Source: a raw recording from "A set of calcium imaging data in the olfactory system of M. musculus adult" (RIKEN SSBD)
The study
In vivo two-photon GCaMP imaging of the adult mouse olfactory system (sensory neuron cell bodies, their axon terminals in glomeruli, mitral/tufted cells), collected to compare activity during nasal airflow and during odors at several dilutions.

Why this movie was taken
It is one trial of a concentration series that includes acetophenone, guaiacol and blank trials. A living, tracheotomized mouse receives artificial sniffing, one cycle per 0.6 s (inferred). Odor: acetophenone 1:2700 (inferred from the file label). GCaMP3, brighter when calcium rises, is in mitral/tufted cells; that these are dendrites in glomeruli is inferred. Both panels show the same 493 x 24 µm strip, 0.66 µm per pixel before 3x enlargement. Top: fluorescence in gray, fixed contrast, gamma 0.8, lightly smoothed. Bottom: dF/F against the mean of 48-53 s, 4 µm blur, detector offset not subtracted: black no change, red +30%, yellow +80%, white +150% or more, blue -25%, cyan -50%. 208 frames, 0.105 s apart, each the mean of 3 scans, cover 48.0-69.8 s of a 73 s recording. Stimulus times are not recorded; odor onset at about 55 s is inferred from other sampled trials, and offset is unknown. No motion or bleaching correction. The trial was not chosen for its content and may be uneventful.

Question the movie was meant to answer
Does fluorescence along the strip change with sniff cycles or around the inferred odor time, and if so where, when and in which direction?

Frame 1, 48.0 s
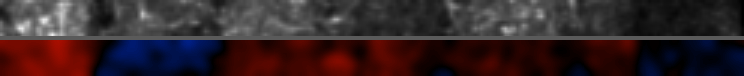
The strip probably crosses several glomeruli of the olfactory bulb. In each, axons of sensory neurons expressing the same odorant receptor release glutamate onto the apical dendritic tufts of mitral and tufted cells, which send the signal on to cortex, while periglomerular and short-axon cells shape it by inhibition. GCaMP3 sits only in the mitral/tufted cells, so brightness reports their calcium, entering through voltage-gated channels and NMDA receptors as they depolarize. In other work, airflow alone can drive this circuit, mainly because sensory neurons respond to air pressure (PMC8007577), and glomeruli lock to the sniff cycle (PMC7378796). The experiment asks how acetophenone, expected near 55 s, adds to or disrupts that rhythm.

Now, before odor, the dendrites are not uniformly at rest. The brightly labelled tuft region at one end is roughly 15% above its 48-53 s mean, its neighbour is 5-10% below, the middle territories are 5-10% above, and the dim far end is near or just below. The switches in sign are sharp and bound patches about 60-85 µm wide, glomerular in scale, so neighbouring glomeruli probably occupy different phases of a sniff-driven cycle. One frame cannot separate that from spontaneous activity or a slight focus shift.

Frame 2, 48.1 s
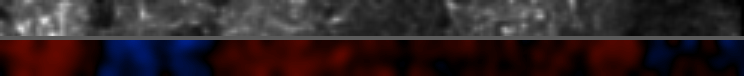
The mitral/tufted dendrites in the brightly labelled end glomerulus are losing calcium. Their excess over the 48-53 s mean falls by about a third, from roughly 15% to 10%, in 0.1 s, and the same bright processes dim without moving sideways. The middle territories fade slightly or hold, the low neighbour begins to rise but stays below its mean, and a patch just before the dim far end holds or rises a little. This mixed pattern argues against a uniform loss of light, though a small change in focal depth remains possible.

The interval is about a sixth of the inferred 0.6 s sniff cycle, so the end tuft is probably on the falling side of an airflow-driven peak. As sensory axons release less glutamate and the dendrites repolarize, calcium entry would drop while pumps and exchangers clear what remains. GCaMP3 releases calcium slowly, so the underlying fall may be faster. Only a return of the peak about one cycle later would show that this is a sniff rhythm.

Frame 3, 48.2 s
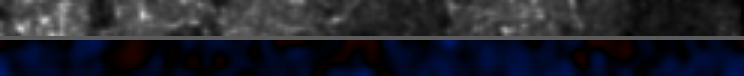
The mitral/tufted dendrites are moving toward their average calcium level from both directions. The end tuft loses the rest of its excess and drops slightly below its 48-53 s mean, still falling, and the middle territories also cross to just below theirs. The low neighbour rises instead, from 5-10% below to near its mean, with one small spot slightly above. The patch before the dim far end loses most or all of its excess.

Opposite changes in adjacent territories, with the bright processes still in place, fit glomeruli driven at different sniff phases. Sensory input to the end tuft is probably waning, while the neighbour begins its own drive or is released from inhibition. The end tuft's fall from about +15% to just below its mean in 0.2 s is within GCaMP3's reach: in beating heart cells it reported decays of about 0.22 s (PMC4630588). Slow sensor release therefore does not rule out a calcium change, although a small depth shift could still contribute. No cycle has yet repeated.

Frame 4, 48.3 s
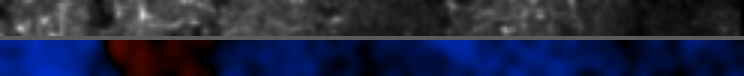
The end glomerulus and its neighbour are now on opposite sides of their average calcium levels. The end tuft falls further, to about 15% below its 48-53 s mean. The neighbouring tuft, about 75 µm wide, rises again, to about 5% above its mean, reversing the pattern at 48.0 s. The middle territories sink to about 5-10% below.

The end tuft has swung from high to low in about 0.3 s, half the inferred sniff cycle, as a rhythm near antiphase with its neighbour would require. Probably the neighbour's mitral/tufted dendrites are being depolarized by later sensory input, while calcium is cleared from the end tuft and perhaps held down by periglomerular inhibition. The sharp border argues against uniform dimming, but the broad decline elsewhere could include a depth shift. Only a repeat would establish a rhythm.

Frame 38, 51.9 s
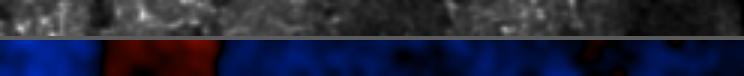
The mitral/tufted dendrites have run through six regular cycles and returned to nearly the same state 3.6 s later. The end tuft peaks about 10-15% above its mean every 0.6 s from 48.6 to 51.6 s and falls about 15% below between peaks, while its neighbour swings by about 5% in almost exact antiphase. This is the repeat the earlier notes lacked, and it makes an airflow-locked rhythm more likely than a chance fluctuation. It precedes the inferred odor, and a blank trial of the same strip shows the same staggered rhythm, so it does not need acetophenone and is the baseline on which odor will act.

The middle territories swing with the end tuft, by roughly 5-10% either way. The patch before the dim far end runs about 0.05-0.1 s later, suggesting a lagging phase. Probably each glomerulus gets airflow-driven input with its own delay, and inhibition may shift the antiphase one. Processes keep their sideways position throughout, and the opposite phases argue against uniform dimming, but rhythmic depth movement remains possible.

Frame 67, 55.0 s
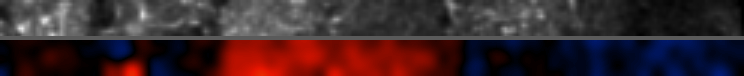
The mitral/tufted dendrites in two adjoining middle territories are being driven abruptly, probably by the first acetophenone input. The 0.6 s rhythm has continued since 51.9 s, but within about 0.1 s these dendrites now go from roughly 5% below their mean to about 20-25% above, across about 145 µm, while their processes brighten in place. The next bright tuft toward the dim far end stays near its mean and the far end slightly below.

Just before, the end tuft fell from about +10% to -10%, as in earlier cycles, and it is now only slightly above its mean. The selective jump, at the inferred odor time, fits sensory axons with suitable receptors releasing glutamate and depolarizing their target dendrites. The same territories make no such jump in the blank trial, which favours odor over an unusually strong airflow peak; persistence would help decide. The neighbour's usual opposing rise is weak, perhaps through inhibition or drift. One small spot along its border with the end tuft has stayed high since about 53 s, so it is following neither the rhythm nor the odor onset.

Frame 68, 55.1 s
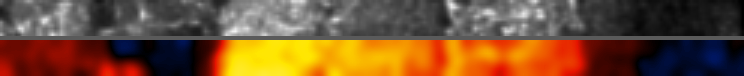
Acetophenone input is probably now recruiting a third glomerulus while the first two respond more strongly. The two middle territories climb from about +20% to roughly +80% in the one nearer the end tuft and +65% in the other. The bright tuft beyond them, about 95 µm wide, jumps from near its mean to roughly +50% in a single 0.1 s step, so it is delayed rather than unresponsive.

These rises far exceed the baseline swings of about 10% in the same territories, making an ordinary airflow peak unlikely. Processes brighten in place while the neighbour stays near its mean and the far end slightly below, so a depth shift is a poor explanation. Probably glutamate from odor-activated axons depolarizes the dendrites, opening calcium channels and NMDA receptors; the lag could reflect weaker receptor affinity or slower spike recruitment. The end tuft, at about +15%, is near the top of its rhythmic range. The neighbour does not join the excitation, and at this phase of its rhythm its level alone does not show inhibition.

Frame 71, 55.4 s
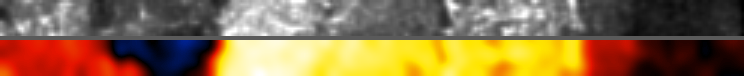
Acetophenone input still holds calcium high, but the three responding glomeruli are levelling off. Most of the gain comes in the first 0.1 s. The middle territory nearer the end tuft then climbs more slowly to about +130% over its mean, its partner holds near +100%, and the third tuft reaches about +100% before slipping to near +80%. Probably calcium entry is approaching balance with clearance as sensory drive and inhibition settle; GCaMP3's slow kinetics would smooth this. The display understates relative changes in dim territories because the detector offset remains, so these sizes do not rank the glomeruli reliably.

The end tuft now also departs from its baseline rhythm. Projecting the inferred 0.6 s cycle, it should have fallen to about its mean by now, yet it has risen to nearly +30%, suggesting weak or late odor drive. The neighbour should be recovering but sits about 5% below its mean, which hints at inhibition or lost airflow drive. The strip just beyond the third tuft rises to +25-30%, then slips back with it; this may be a weak response of its own or out-of-focus light from the bright dendrites beside it.

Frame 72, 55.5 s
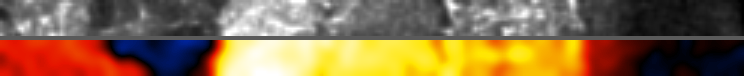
The third tuft keeps a sniff-paced swing on top of its acetophenone response, while the middle pair stays flat. Calcium in the middle territory nearest the end tuft holds around +130%, and its partner stays near +100%, but the third tuft slips from about +80% to +70%. The dip falls where its own baseline rhythm would put a trough, so glutamate release onto its dendrites is probably still waxing and waning with each sniff, and clearance briefly exceeds entry. The strip beyond it falls too, to about +15%, and the far end dips to about its mean. That shared decline could reflect less stray light from the third tuft, a sniff trough of their own or a small local depth change.

By the baseline rhythm, the end tuft should now be near its trough and its neighbour near its peak. Instead, the end tuft stays near +30% and the neighbour remains about 5% below its mean. This strengthens the case that odor has overridden the airflow rhythm in both, with inhibition or lost drive in the neighbour.

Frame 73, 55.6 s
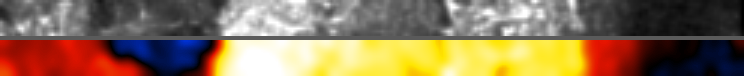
Acetophenone-driven calcium is rising again in the third tuft. Its mitral/tufted dendrites go from about +70% to roughly +100% in 0.1 s, regaining their level before the dip. Both middle territories edge up with it, to about +140% and +105%.

The rebound comes about one inferred sniff after the first response, so a new pulse of odor-laden air is probably renewing glutamate release onto dendrites that have not yet cleared their calcium. However, the strip just beyond the third tuft recovers with it, from about +15% to +25%, so stray light or a brief local depth change could explain part of the shared dip and return.

The end tuft slips to just under +25%, when its baseline rhythm would have it rising, and its neighbour stays about 5% below. Renewed excitation is therefore selective. The end tuft may already be losing drive, and weak inhibition in the neighbour remains plausible.

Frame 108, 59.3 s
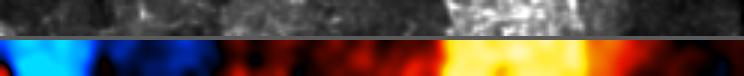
Acetophenone's effect has narrowed mainly to the third tuft and the strip beyond it. The third tuft pulses every 0.6 s between about +65% and +120%, so odor probably still arrives with each sniff. The strip beyond pulses to +60% or more, trailing the third tuft slightly and starting to climb later, so it probably has its own odor input. The dim far end also gains small pulses, about 0.1 s behind. The two middle territories step down sniff by sniff and by about 58 s reach within 20% of their means, with small pulses left. They have probably lost drive through receptor adaptation, reduced glutamate release or growing inhibition.

The end tuft falls through its mean at 55.9 s and by 57.3 s is about 45% below, far under its baseline trough, and its 0.6 s pulse nearly vanishes. Faint processes remain in place, and the same loss follows two stronger acetophenone doses but not guaiacol or a blank, so chance focus drift is unlikely. These dendrites must have lost ongoing drive, through adapted or blocked sensory neurons or strong inhibition. The neighbour, about 10% low, also loses most of its rhythm while its processes stay visible, which argues that the baseline swings are not mainly movement.

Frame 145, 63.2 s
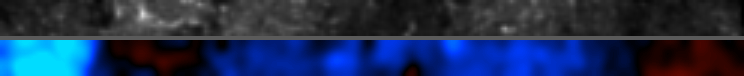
Acetophenone drive ends and the third tuft drains. Its dendrites pulse to about +100% each sniff until 61.2 s, then fall without another pulse through their mean near 61.8 s to about 20% below, and the strip beyond follows. Odor has probably ended near 61.3-61.8 s: the end tuft's small pulses in a blank trial and the far end's response to guaiacol also stop near 62 s, so adaptation under continuing odor is a poorer explanation.

The three main responders now sit about 15-20% low, while the far end, whose last large pulse comes at 61.8 s, is slightly above its mean. Uniform bleaching is therefore unlikely; after-inhibition or adapted sensory input could explain the undershoot.

The neighbour regains its 0.6 s rhythm from about 62.1 s and is near its mean, so its suppression was reversible. The middle territory beside it makes small pulses again at 62.3 and 62.8 s, the second just reaching its mean, and is now between peaks as the neighbour rises: the airflow rhythm is returning in antiphase. The end tuft stays nearly 50% low without pulsing, so its loss outlasts the odor.

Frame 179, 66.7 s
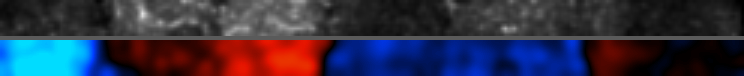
The middle glomerulus nearest the end tuft has rebuilt a strong sniff-paced activity by itself. Its mitral/tufted dendrites, 10-15% below their mean at 63.2 s, pulse to about +20% at 63.5 s and +30% at 64.1 s, then climb sniff by sniff to nearly +60% at 66.5 s, before falling to about +30% within 0.2 s. Their processes brighten and dim in place up to a sharp border, which makes drift an unlikely cause. Each pulse is about twice as large as before odor and rides on a raised level.

Its partner and the third tuft stay about 5-20% low with weak pulses, so a fresh full odor pulse is unlikely. Probably adaptation or inhibition is lifting from this glomerulus, letting airflow or residual odor drive its dendrites more strongly than before. A similar rebuild occurs after acetophenone at 1:900, only later, but not within the recording at 1:100, as slower recovery from a stronger dose would predict. The neighbour rises to about +10% as these dendrites fall, restoring the antiphase, with peaks now above its earlier ones. The end tuft stays nearly 50% low.

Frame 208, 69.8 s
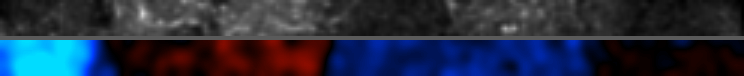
The middle glomerulus nearest the end tuft keeps its sniff-paced calcium pulses, larger than before odor but now shrinking. Five more follow, every 0.6 s, their peaks slipping from about +55% to just over +40%, and in the last one its mitral/tufted dendrites fall through about +25% to only +10%, with their processes dimming in place. The regularity makes a chance burst unlikely. Lingering odor, rebound from inhibition or raised excitability could enlarge each airflow-driven pulse, and the decline suggests that this extra drive is fading.

As these dendrites lose calcium, the neighbour climbs from slightly below its mean to about +5%, as the baseline's antiphase would predict. The partner and third tuft swing weakly, from near their means to 10% low, but they have recovered a little since 63.2 s. Their drive is probably still partly adapted or inhibited.

The end tuft remains nearly 50% low without pulsing, more than twelve seconds after it collapsed. Its faint processes have not moved, and the tuft is bright again at the start of the other acetophenone trials, so the loss is probably a slowly reversible suppression or lost sensory drive. Recovery within this trial is selective and incomplete.

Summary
Mitral/tufted dendrites in neighbouring glomeruli take glutamate from odorant-receptor-specific sensory axons, and local inhibition probably shapes their calcium. From 48.0 to 54.9 s, calcium swings by about 5-15% every 0.6 s along the strip, the end tuft and its neighbour in antiphase. From 55.0 s, probably as acetophenone arrives, two middle glomeruli and then a third (55.1 s) rise to about +100-140%. The end tuft rises to about +30%, falls through its mean at 55.9 s and by 57.3 s is about 45% below it, losing its rhythm; the neighbour sinks about 10% and flattens.

The middle pair steps down to near its mean by about 58 s. The third tuft pulses with each sniff between +65% and +120% until 61.2 s, and the strip beyond it, where the kymograph was taken, pulses slightly later. All then drain to or below their means. From 63.5 s the middle glomerulus nearest the end tuft pulses again, to nearly +60% at 66.5 s, then declines. The end tuft never recovers in this trial.

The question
Yes to both. Before odor, fluorescence cycles at 0.60 s with fixed phase differences; a blank trial of the same strip shows the same rhythm. It almost vanishes in the end tuft and shrinks in the neighbour during odor while their processes stay in place, so movement is not its main source. Airflow was not recorded, so the link to sniffing rests on the inferred cycle.

Around the inferred odor time, fluorescence rises in three territories from 55.0-55.1 s and in the strip beyond, while the far end gains smaller pulses, understated because the detector offset remains. It falls modestly in the neighbour and deeply in the end tuft. The middle and third territories do not jump in the blank, so acetophenone is the likely cause. The blank is not silent, though: its end tuft pulses from about 55.7 to 62 s, perhaps from trace odor or a flow change. Odor offset near 61.3-61.8 s is inferred.

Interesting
1. The end tuft switches from brief excitation to lasting loss, nearly 50% low at 69.8 s. I am fairly confident that this is biological: it recurs at two stronger acetophenone doses, not with guaiacol or a blank, without sideways motion. Very sensitive sensory neurons may have adapted or stopped firing, or inhibition may persist; imaging their terminals, with and without GABA-receptor blockers, would separate these.

2. Responders last for different times: the middle pair collapses over about 3 s while the third tuft pulses for 6 s. I am confident of the difference, not its cause. In other work, habituation to a 30 s odor reflected reduced peripheral input (PMC4585128), yet output can also adapt to repeated odor while input stays fairly stable (PMC8474650). Imaging both in the same glomeruli would show where this decline arises.

3. After odor, one middle glomerulus pulses about twice as strongly as before, while its partner stays low. I am confident of the pulses, which also return, later, after a stronger dose. They could reflect recovery from adaptation with residual odor, or rebound excitability; pausing airflow after odor would test whether it drives them.

